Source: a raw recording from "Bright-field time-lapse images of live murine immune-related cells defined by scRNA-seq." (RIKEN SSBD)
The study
The depositors filmed single live mouse cells in bright field, then isolated them with an automated cell picker and assigned each cell's type by single-cell RNA sequencing. One set covers three cell lines (T cell, leukemia, hematopoietic progenitor), the other primary blood mononuclear cells.

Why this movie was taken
It is one of many single-cell recordings, collected to pair label-free images with a sequencing-based cell type; it was not chosen for a particular event. This cell is typed as hematopoietic progenitor line; the three lines were imaged as a mixture (inferred from the file name). Nikon Ti2-E, 20x objective, transmitted light, one focal plane, 30 frames 1 min apart (0 to 29 min). No markers: grey level is optical contrast and depends on focus. No treatment or stimulus is recorded; medium, temperature and substrate are unknown. The field is a 32 x 32 µm crop, enlarged 4x to 0.08 µm per pixel, with fixed contrast and no averaging. The crop appears re-centred on the cell in each frame (inferred), so travel across the dish cannot be read. No internal structure is labelled.

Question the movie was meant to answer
How do this cell's outline, size and internal texture look over 29 min, and do they change?

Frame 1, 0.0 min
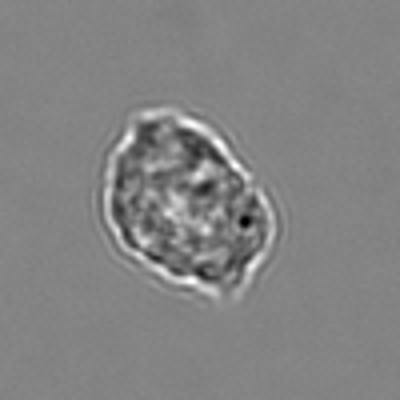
This is one living cell of a mouse hematopoietic progenitor line, a proliferating blood precursor. Cells of this kind generally have a large nucleus, cytoplasm crowded with mitochondria and vesicles, and a thin actin-myosin cortex under the membrane. Cortical tension tends to round the cell. Where actin polymerisation pushes outward, or the membrane detaches from the cortex and pressure inflates a bleb, the outline bulges. With no stimulus recorded, the movie asks how much shape, size and internal texture vary spontaneously over 29 min, in a cell whose type was later assigned by sequencing.

At the start the cortex is not under uniform tension, because the cell is an irregular oval, about 12 by 16 µm, rather than a sphere. A shallow notch sets off a rounded lobe on one flank, and one end tapers to a tip where the bright edge fades, probably a thin or out-of-focus protrusion. Lobe and tip could be actin-driven or bleb-like; one frame cannot say. The edge is otherwise continuous and the interior finely mottled, consistent with an intact cell packed with organelles, although no nuclear boundary can be made out. A compact, dark body in the lobe, just under 1 µm across, may be a lipid droplet, granule or vesicle, and offers a landmark for following internal movement.

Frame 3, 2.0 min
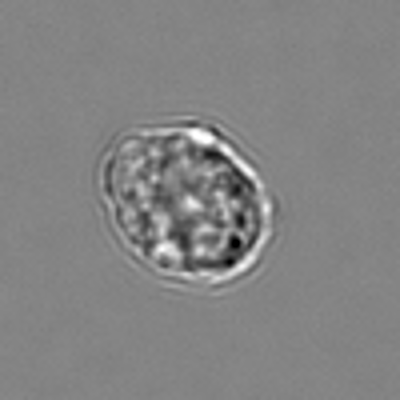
The cell's cortex is remodelling within a minute, so the initial irregular shape was a passing stage in active shape change. By 1 min the tapered tip has rounded off, while the opposite end has pushed out a lobe about 5 µm wide with a narrowed base and the neighbouring flank has turned concave. By 2 min that lobe is gone and the cell is a smoother, more compact oval, roughly 12 by 14 µm.

Such speed would suit a bleb that inflates and is then pulled back by a rebuilt actin-myosin cortex. The lobe's mottled contents, however, suggest that organelles entered it, so a contractile bulge or actin-driven pseudopod is also plausible. The thick, bright edge near its former site may be folded membrane or retracted cortex.

The dark body has shifted by about 2 µm toward the formerly tapered end, probably carried by cytoplasmic flow or cell rotation. The smaller footprint need not mean lost volume, because cell height and focus may also have changed.

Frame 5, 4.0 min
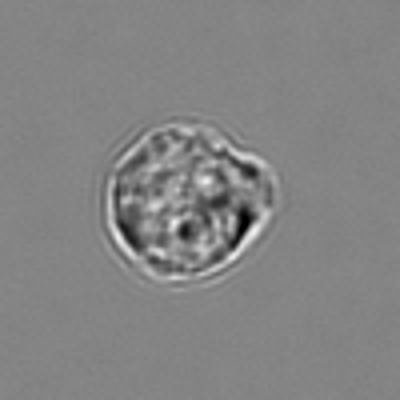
The cell first rounds up, then breaks its symmetry again within a minute, so the compact shape was only a pause in cortical remodelling. By 3 min it is almost circular, about 13 µm across, apart from a small corner on one flank. By 4 min a broad lobe occupies that flank, about 5 µm wide and 2 µm high, with a concave shoulder beside it.

Cortical contraction probably rounds the body, while a locally weak or detached cortex lets pressure push the lobe out. Its outer part is smoother than the mottled body, which leans toward a bleb, but actin-driven protrusion remains possible. At 3 min, narrow caps outside two thick bright bands could be membrane lifted from the cortex. Those bands fade by 4 min, though a focus change could also explain this.

The dark body, if it is the same one, has moved about 4 µm inward from the periphery, as flow or cell rotation would produce. The footprint changes little, giving no sign of swelling or shrinkage.

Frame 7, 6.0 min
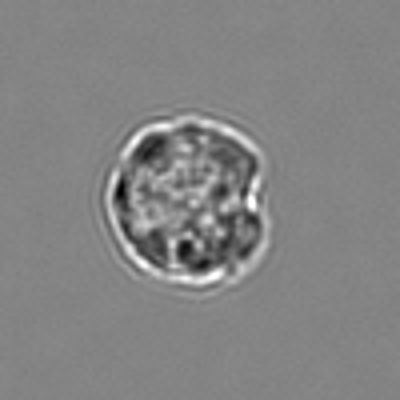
The cortex takes back one bulge and makes others within a minute, so its weak or protruding site is not fixed. By 5 min the flank lobe has withdrawn, leaving a small cap on a neighbouring side and a blunt corner near the old lobe. By 6 min the cap has flattened, while the corner has become a rounded lobe about 5 µm wide, set off from the body by a cleft about 1 µm deep with a very bright edge.

Local actomyosin contraction could pinch in the cleft while pressure or actin pushes out the lobe beside it. The lobe contains some texture, so it is not clearly a bleb.

The likely dark body shifts about 2 µm, then about 3 µm back toward the periphery, a reversal that suggests churning or rocking rather than steady flow. Internal texture coarsens at 5 min and turns finer at 6 min, which rotation or focus could explain. The footprint widens by about 15% between 5 and 6 min, from a mean diameter near 12.7 to 13.6 µm. That is too fast for growth; flattening, turning or a focus change is likelier, so no volume change need be inferred.

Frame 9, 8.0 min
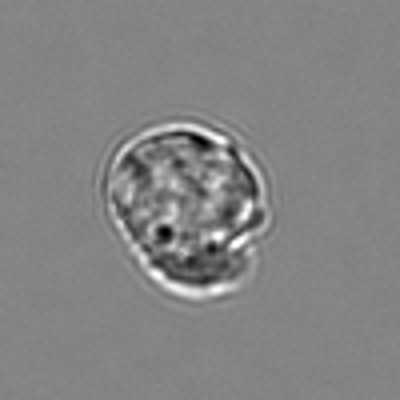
The cell now keeps and enlarges a protrusion instead of withdrawing it, so cortical activity has stayed polarised to one side for about two minutes. At 7 min the cleft lobe is a blunt corner and the opposite flank turns concave, as if the cortex were squeezing a neck. By 8 min that flank has straightened, while the lobe has broadened into a cap about 8 µm wide and the cleft has deepened into a slanting slit about 3 µm long.

Persistence and texture favour a contractile or actin-supported protrusion over a single short-lived bleb. The slit is probably folded membrane between cap and body, perhaps overlapping in projection. Because the constriction is one-sided, it does not look like division. A small smooth knob at the slit's mouth could be a new bleb.

The likely dark body moves about 2 µm, then nearly halts where the cap meets the rounder body. That body may hold the nucleus, though no envelope is resolved. The cell lengthens slightly, without clear swelling.

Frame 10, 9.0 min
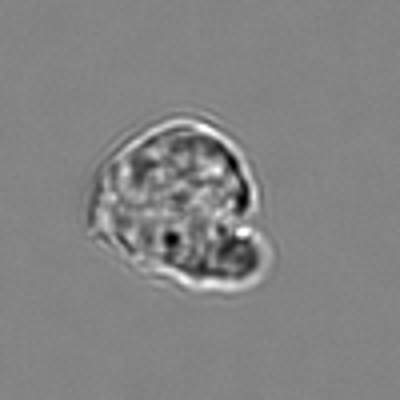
The cell keeps its protrusion for another minute but reshapes it, concentrating the broad cap into a rounded lobe about 4-5 µm wide on the cleft side. The flank beneath has become slightly concave, so contraction there may be pushing cytoplasm sideways into the lobe. Its mottled contents still argue against a freshly inflated, organelle-free bleb.

The long slit has given way to a short notch with a very bright spot at its base, probably because the fold opened or turned relative to the focal plane. The small knob at its mouth is gone, as a short-lived bleb or a shifting fold would be.

On the side away from the notch, the smooth margin has become a faint, angular edge with a pointed corner. This could be a thin protrusion or a local adhesion, though defocus could exaggerate it. The cell may be polarising between corner and lobe, but directed migration cannot be judged. The dark body moves less than 1 µm, so this remodelling has not carried it into the lobe.

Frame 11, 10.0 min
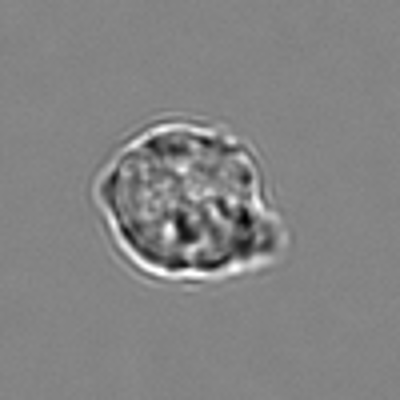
The cell rounds up its main body again but does not fully retract the lobe, which is now a blurred stub about 4 µm wide and 2 µm long. The flank beneath has changed from concave to convex, and the notch has opened into a shallow shoulder without its bright spot. Relaxation of a local constriction, with cytoplasm flowing back into the body, would explain both, although part of the lobe may have tilted out of focus.

At the opposite end, a smooth pointed cap projects about 1.5 µm beyond a curved inner border. This could be thin cytoplasm or lifted membrane beside the organelle-filled body, or possibly the nucleus. It lies about 3 µm along the margin from the earlier corner, so the protrusion may be new, or the cell may have turned.

Coarse dark and bright structures now cluster toward the stub, with finer texture elsewhere, as organelle redistribution or rotation could produce. The dark body is no longer compact, and an elongated dark patch about 1 µm away makes its identity uncertain.

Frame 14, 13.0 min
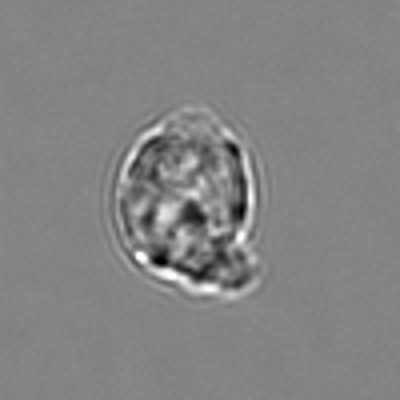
The cell now has two unlike ends, with an organelle-rich lobe kept at one and a thin new cap opposite. At 11 min the lobe is again sharply rounded, about 5 µm wide and full of dark, grainy contents, so its blurred look at 10 min was probably partly tilt or defocus rather than retraction. The pointed cap of 10 min has gone by then. The lobe pales at 12 min, then becomes smaller and crumpled by 13 min.

Over that last minute the body narrows to about 11 µm and lengthens to 15 µm, while a pale cap about 5 µm wide and 2 µm high appears opposite the lobe. Cortical squeezing near the lobe, where the margin flattens and brightens, could push cytoplasm into a bleb there; an actin-driven front is also possible.

Coarse dark structures stay toward the lobe side throughout, which weakens whole-cell tumbling. Migrating blood cells often keep organelles in a contractile rear, the uropod, so this lobe may be one, but the re-centred crop hides any travel.

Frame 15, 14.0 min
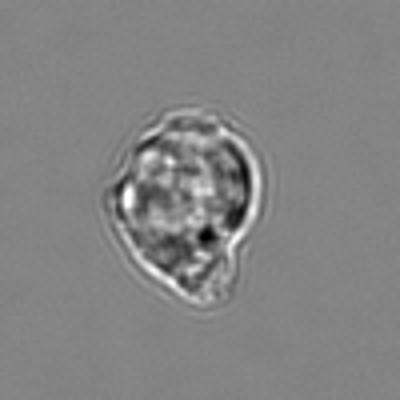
The cell keeps its two-ended organisation but recasts the organelle-rich end, from a crumpled side lobe into a tapered tail nearly in line with the opposite cap. The main body rounds out on the tail's concave side, leaving a sharp neck, and the whole cell is now teardrop-shaped, about 11 by 16 µm. Cortical contraction around the tail could drive cytoplasm into the body, which fits a uropod-like rear, though rotation could also realign the lobe and travel remains hidden.

The opposite cap persists but is flatter, with a crisper edge and darker contents. A bleb regaining its cortex and filling with cytoplasm would look like this, as might a focus change. A new bulge, about 3 µm wide and 1 µm high, appears on one flank over a very bright inner spot, possibly membrane lifting from the cortex there. Protrusion is therefore not confined to the cap.

A compact dark body lies near the neck, but it cannot be matched confidently to either dark patch at 13 min.

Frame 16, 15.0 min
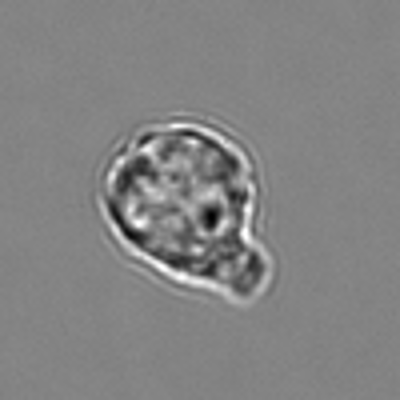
The cell turns its organelle-rich tail into a blunt, well-defined knob, keeping a two-ended shape about 12 by 16 µm. The knob is about 4 µm wide, has a sharp neck on one side, and carries mottled contents to its tip. It is therefore not an empty bleb, and the grainy tip at 14 min was probably partly out of focus. A contractile neck with cytoplasm pressed into the knob still suits a uropod-like rear, but no travel can be read.

The tail, dark body, thick dark margin and probable remnant of the opposite cap all shift in the same sense around the cell, by roughly 25-40°. The tail thereby returns close to the lobe's position at 13 min, so the cell has probably rocked back in plane while deforming, and part of the tail's realignment need not be remodelling.

The opposite cap shrinks to a low rise and the flank bulge flattens, as cortical recovery after blebbing would produce. The dark body, if the same, moves about 1.5 µm and stays outside the knob; its bright surround suggests a refractile droplet or granule, or defocus.

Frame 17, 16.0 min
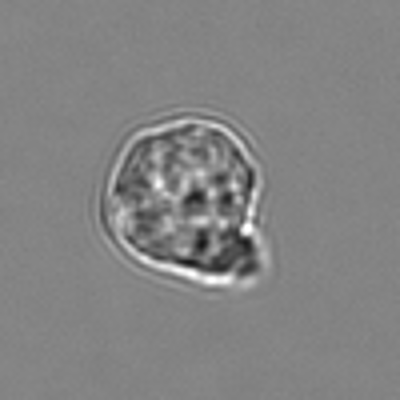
The cell partly draws its organelle-rich knob back into the body, shortening by about 1 µm, from about 16.4 to 15.4 µm, while the body rounds to about 12-13 µm. The knob becomes a short wedge, still dark and textured, so its contents have probably been compacted or have flowed back toward the body rather than the lobe being lost. Its blurred tip means some of the shortening could be tilt out of focus.

The neck persists on the same side, now with a very bright spot at its base like the one at 9 min. Membrane folding as the knob withdraws is a likely cause. Together, the neck and dark contents suggest a repeatedly contracting, uropod-like end, without showing migration.

The opposite cap and flank bulge have smoothed away, as after cortical recovery. A faint crescent on the side away from the neck may be slight new membrane lifting. Three dark patches now lie about 2 µm from the former dark body, so it can no longer serve as a reliable landmark.

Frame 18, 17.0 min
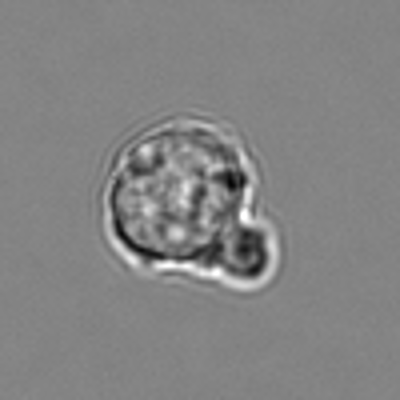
The cell pushes its organelle-rich end out again within a minute, turning the short wedge into a sharply rounded knob about 4 µm wide and lengthening by about 0.5 µm. The withdrawal at 16 min was therefore brief, or partly tilt out of focus. The neck is now two-sided: the bright fold persists on one flank, and the opposite margin has turned from straight to concave. Cortical actomyosin tightening around the base, with pressure rounding the knob, would explain this. The knob's dark, ring-like contents again argue against an empty bleb. Its small size and repeated reshaping make cytokinesis unlikely, while a recurrent uropod-like end remains plausible.

The main body rounds to about 11-12 µm, and its dark inner border now curves inward across the neck. This could be the edge of a large nucleus, too wide to enter the knob, or simply the rounded body overlapping the neck. A faint margin about 1 µm outside the body, away from the knob, may be lifted membrane. The internal dark patches have rearranged too much to match individually.

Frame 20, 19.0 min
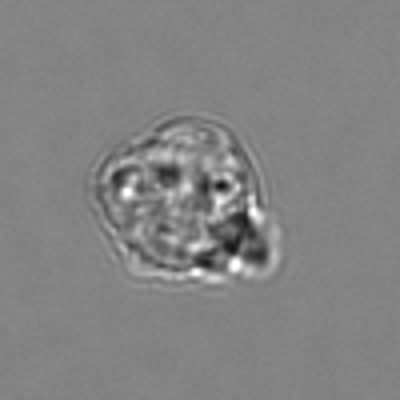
The cell again draws its organelle-rich knob partly back, much as it did at 15-16 min. Between 17 and 18 min the knob pales and its reach beyond the body falls from nearly 4 to about 3 µm, with bright folds on both sides of its neck. By 19 min it is a blurred wedge of about the same reach, whose dark contents run into the body, as expected if the neck relaxed and organelles flowed back, though tilt out of focus could contribute. The site persists through both cycles, which favours a stable contractile pole over randomly placed blebs.

The body widens by only about 0.5 µm as the knob shortens, and is back near 11.6 µm at 19 min with an unchanged or slightly smaller footprint, so any returned cytoplasm leaves no lasting swelling. A notch forms on the side away from the knob at 18 min and becomes a shallow dip beside a broad, textured bulge at 19 min, so protrusion resumes there too. The curved border across the neck is no longer distinct, leaving the suggested nuclear edge unconfirmed.

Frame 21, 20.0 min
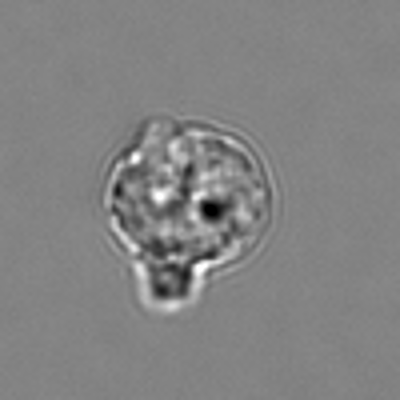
The cell swings its organelle-rich knob about 70° around the body and sharpens it, turning the blurred wedge into a crisp, straight-sided stub about 5 µm wide with a two-sided neck. The knob reaches a little over 3 µm beyond the body, hardly more than before, so this is less a new extension than a better-defined neck. Tightening of cortical actomyosin around its base, with cytoplasm pressed inside, would explain it, as could the knob tilting back into focus. Its dark, mottled contents again argue against an empty bleb.

A ring-edged dark body shifts in the same sense as the knob, by roughly half as much, so whole-cell turning probably carries the pole, but a new knob at another site is possible. The stable pole proposed at 19 min is therefore less certain.

Meanwhile the body becomes nearly round, and the broad bulge smooths out. A pale cap about 3 µm wide, poor in texture, rises roughly opposite the knob, probably a small bleb. The dark body looks larger and darker, which a focus change or clustered organelles could produce.

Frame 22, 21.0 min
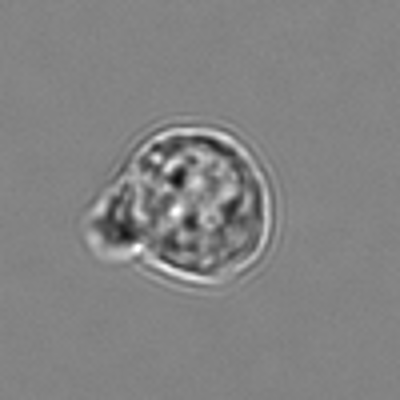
The cell swings its organelle-rich knob about another 60° in the same sense, while the straight-sided stub becomes a blurred wedge with a base about 6 µm wide. The wedge still projects between 2 and 3 µm and the whole cell shortens by only about 0.5 µm, so little of the knob has been withdrawn. The neck has opened on one side, where body and wedge now share a nearly straight margin, but remains pinched on the other, with a bright fold. One-sided relaxation of contractile cortex would let cytoplasm and organelles mix back into the body, consistent with dark, streaked contents reaching across the base. Tilt could account for some of the blur.

Two swings in the same sense make turning of a loosely held cell likelier than a new protrusion each time, but the dark body no longer matches one patch confidently, so internal rotation is not confirmed.

The pale cap is gone and the body margin is smooth, as after cortical recovery from a small bleb. A dark crescent inside that margin could be cytoplasm around a large nucleus, though focus could also produce it.

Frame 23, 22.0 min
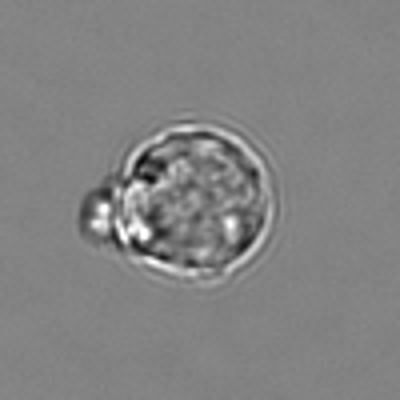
The cell separates its organelle-rich knob from the body more sharply than before, turning the broad wedge into a rounded bead about 3 µm long and 4-5 µm wide. The body closes into a near circle about 12 µm across, and a bright-edged border now crosses the base where contents ran through at 21 min. Cortical actomyosin tightening around the whole neck would do this without much new extension. The knob's contrast has reversed to a dark rim around bright spots, so it has probably tilted out of focus; a knob in another cell of this line also shows a bright interior at first and a dark one later while it stays in place. The border could then be overlap, and neither a narrow connection nor full pinching-off can be shown.

The knob stays within about 10° of the wedge's position, so turning has paused and this is probably the same pole. Bright and dark structures crowd inside its base and along the body margin, around a finer-textured centre. A large nucleus displacing organelles outward would fit, but no envelope is resolved and the focus has changed.

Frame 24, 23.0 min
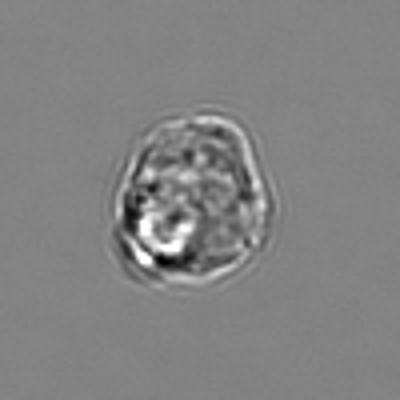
The cell no longer holds its organelle-rich knob out to the side. The knob has either been drawn back into the body or swung above or below it. A bright, incomplete ring about 4-5 µm across, close to the knob's former width, now lies inside the nearby margin with dark material around it. Returned organelles gathered at the pole could produce this, but so could the knob overlapping the body out of focus. The short, very bright fold at the adjacent edge, with a faint crescent outside it, is probably the remnant of the neck.

The fold and ring lie about 35-40° back from the knob's last position, between where it stood at 20 and 21 min. The pole's swing has therefore probably reversed, as a loosely held cell rocking in place would do. Complete pinching-off now looks less likely, though overlap prevents excluding it.

Meanwhile the body changes from a near circle to a dome about 12 by 14 µm, narrowing to a blunt, finer-textured end roughly opposite the ring. Cortical contraction near the knob's pole could push cytoplasm that way, and actin-driven protrusion is also possible. The footprint falls by roughly a tenth, which losing the knob from the side view can explain without loss of cell material.

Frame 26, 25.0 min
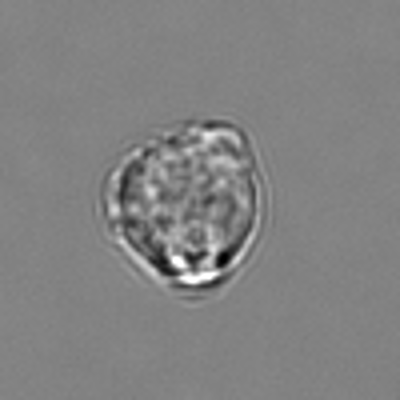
The cell brings its organelle-rich knob back into view by 24 min, then hides or withdraws it again by 25 min, so this pole outlasts its disappearances. The knob returns about 3 µm long and 5 µm wide, within about 10° of the fold left at 23 min. The bright ring inside the body vanishes as it does so, suggesting the knob had overlapped the body. Some retractions counted earlier may therefore have been tilts, and complete pinching-off at 22 min is now unlikely.

By 25 min the neck is gone. The flanks converge in nearly straight lines on a blunt end about 3-4 µm wide, with a bright fold and strongly contrasting bodies crowded behind it. Contractile cortex drawing the knob inward could do this, as could renewed tilt. If this end is the same pole, it has moved about 30° more in the backward sense begun at 23 min, and is now close to where the knob stood at 20 min.

Roughly opposite, a pale rim at 24 min gives way to a textured lobe about 4 µm wide and a finely scalloped margin. Cytoplasm pushed from the contractile pole, or actin-driven ruffling, could produce these; the rim may have been lifted membrane.

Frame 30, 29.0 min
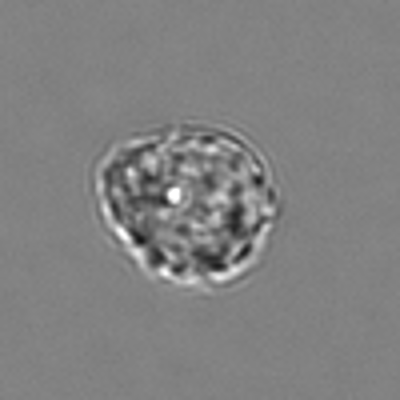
The cell pushes its organelle-rich knob out once more, then ends the recording without it. At 26 min the knob is about 4-5 µm wide and roughly 30° beyond the blunt end of 25 min, with a sharp border across its base and a near-round body of about 12 µm. If it is one pole, it has swung back about 110° since 22 min, to within about 30° of where it stood at 19 min. From 27 to 29 min no knob is visible, its longest absence since it became persistent at about 8 min. Relaxed neck cortex letting the contents return would explain this, and the body widens to about 13 by 14 µm, but tilt behind the body remains possible.

Cortical activity now spreads around the cell, with a scalloped margin at 27 min, corners and beading at 28 min, and a broad, blunt-cornered oval by 29 min. A compact bright body may be the dark-centred body of 26 min seen at another focus, probably a refractile droplet or granule.

Over 29 min, outline and texture vary greatly without clear growth, lysis or division. Even the recurrent pole was not constant, and whether it served as a uropod remains unknown.

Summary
This hematopoietic progenitor cell behaves as a pressurised body in a contractile actomyosin cortex (inferred, since nothing is labelled). Where the cortex tightens, the outline rounds or pinches; where it weakens, detaches or is pushed by actin, the outline bulges. From 0 to 7 min the cell made and withdrew lobes at several sites within a minute or so, nearly rounding at 3 min. At about 8 min it kept one protrusion, which became an organelle-rich knob with a neck by 9 min. Through 26 min the knob alternated between crisp stub, blurred wedge and brief absence. Contraction and relaxation of the neck probably shortened it by about 1 µm at 15-16 and 17-18 min, but several later changes, as at 20-23 min, may be mainly tilt through the focal plane. Pale caps and flank bulges came and went elsewhere, as at 13-15 and 20 min. The knob stayed on one side until 19 min, apart from a brief 30° excursion at 14 min, then swung about 140° around the cell by 22 min and back about 110° by 26 min, probably by whole-cell rocking. From 27 min no knob was visible, and the cell ended as a broad, blunt-cornered oval.

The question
The movie answers this partly. The outline clearly changes: irregular oval at 0 min, lobed at 9 min, knobbed at 15 min, wedge-ended at 21 min and blunt oval at 29 min. Size shows no clear trend. The body stays about 11-14 µm across, the footprint varies between about 125 and 150 µm², and length peaks at 16-17 µm both in the tapered cell at 0-1 min and when the knob extends at 15-19 min. Volume could be steady, but one plane cannot measure it. Texture stays mottled throughout, while its coarseness and dark and bright bodies change between frames. Organelle movement, cell turning and focus cannot be separated there, and no nucleus is resolved. Lysis and completed division are not seen. Travel cannot be read. One cell cannot show what is typical of its type: of three other recordings of this line, two show rounded cells without a lasting knob, and one keeps a knob at each end for 29 min.

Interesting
1. The organelle-rich knob recurs for about 18 min, unlike the brief early lobes. It could be a uropod-like contractile rear; chemokine-stimulated blood cells, including progenitors, form uropods [PMC2794375], and lysosomes gather there and promote myosin II contraction in motile dendritic cells [PMC8184920]. Recurrence is fairly certain, a single persistent pole is moderately likely, and uropod identity is a guess. Uncropped tracking, with live myosin and membrane reporters and staining for ERM proteins or CD44, would test it; ROCK or myosin inhibition should weaken the neck.

2. The knob's position moves by up to about 70° in a minute, first one way (19-22 min) and then back (22-26 min). This suggests that a loosely attached cell rocks and carries its pole. Confidence is moderate, because the internal texture changes too much between frames to confirm the turning, and a new knob could form elsewhere. Fast three-dimensional imaging with nuclear and mitochondrial dyes, on adhesive and non-adhesive substrates, would distinguish these.

3. A compact body looks dark at 0 and 9 min, and a bright one appears at 29 min. These could be one refractile lipid droplet or granule seen at different focus, but identity is uncertain because tracking was lost. Focal stacks with lipid-droplet and lysosome dyes would test this.

